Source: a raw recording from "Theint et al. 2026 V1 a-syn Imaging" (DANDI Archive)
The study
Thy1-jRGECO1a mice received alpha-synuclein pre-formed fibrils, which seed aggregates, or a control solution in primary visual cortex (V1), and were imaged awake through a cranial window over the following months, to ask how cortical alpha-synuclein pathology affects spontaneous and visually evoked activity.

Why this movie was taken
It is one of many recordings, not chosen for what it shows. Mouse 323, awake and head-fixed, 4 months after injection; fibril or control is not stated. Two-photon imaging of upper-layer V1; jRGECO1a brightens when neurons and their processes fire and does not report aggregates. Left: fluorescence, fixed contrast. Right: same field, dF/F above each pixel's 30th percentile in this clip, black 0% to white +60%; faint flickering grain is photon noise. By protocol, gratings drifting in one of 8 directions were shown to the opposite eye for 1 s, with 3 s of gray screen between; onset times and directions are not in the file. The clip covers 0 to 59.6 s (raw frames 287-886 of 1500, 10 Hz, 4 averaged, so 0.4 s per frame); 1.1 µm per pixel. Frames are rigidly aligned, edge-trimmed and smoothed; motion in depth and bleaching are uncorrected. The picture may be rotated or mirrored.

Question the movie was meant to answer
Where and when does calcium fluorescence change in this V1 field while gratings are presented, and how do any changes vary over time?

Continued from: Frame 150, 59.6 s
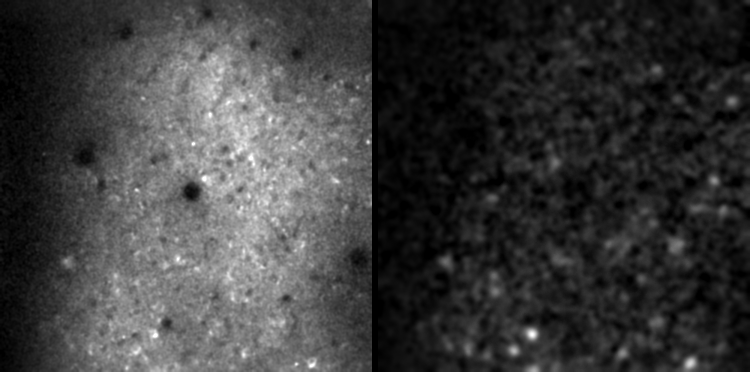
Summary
In upper-layer V1, excitatory neurons receive visual, local and arousal-related input through the neuropil; calcium entering during firing brightens jRGECO1a. Two patterns ran through this minute. First, neuropil swung irregularly between near silence and brief broad volleys, strongest at 0.0-2.4, 4.4, 7.2, 11.6, 24.4, 31.6, 38.4, 43.6-44.0, 47.6, 50.8 and 53.2 s, with the deepest lulls at 40.4-40.8, 46.0 and 52.8 s. Shared input followed by calcium clearance would produce this. Falls within one frame fit the sensor's half-decay of 0.11-0.18 s in V1 cells of these lines [PMC6181368].

Second, more than a hundred small sites, many of them somata, followed a 4.0 s rhythm through all fifteen cycles. They formed two sets about half a cycle apart: one came on near 1.2-2.8 s, 5.2-6.8 s and so on, the other near 3.2-4.0 s, 7.2-8.0 s and so on. Fine puncta and vessels stayed in focus, apart from a smeared frame at 38.0 s, so the turnover of active cells is mostly real.

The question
Largely answered. Fluorescence changes in neuropil across most of the labelled field and in scattered compact sites. The sites are paced at 4.0 s, the grating interval. Almost none keep nearby intervals such as 3.6 or 4.4 s, and no such rhythm appears in a recording of this mouse before a black screen. Stimulus-paced firing is therefore likely. Neuropil follows the cycle only weakly (about a fifth of its variance), and volleys of the same size occur before the black screen, so most are probably spontaneous or arousal-linked.

Over the minute, neuropil was highest in the first seconds and sank by a few percent, where bleaching may contribute; the number of active sites did not change. Without onset times, neither set can be assigned to grating or gray screen, and direction tuning cannot be read. Nothing here can be attributed to alpha-synuclein.

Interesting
1. One soma came on in twelve successive cycles from about 5 to 51 s, most strongly at about 33-39 s, and hardly at all after 53 s. With eight directions in play, that implies broad tuning or a response to the change of screen, then waning or a shift of state. Recurrence: sure; cause: unsure. Align the full recording to stimulus logs.

2. Two sets of cells alternate. The set lasting about 1 s, in step with the weak neuropil maximum, could answer the grating, and the longer-lasting set the gray screen. The alternation is clear; the assignment is a guess. Vary grating duration and see which set follows.

3. Somatic firing and neuropil separated: the recurring soma was strong at 37.6 and 42.4 s over low neuropil and silent during the 31.6 s volley. In mouse V1, stimulus-independent neuropil changes are coherent over at least 200 µm, more so than cell firing [PMC5519560], so neuropil here may report distant input or brain state. Moderately sure. Record running and pupil size with soma-targeted and axonal sensors.

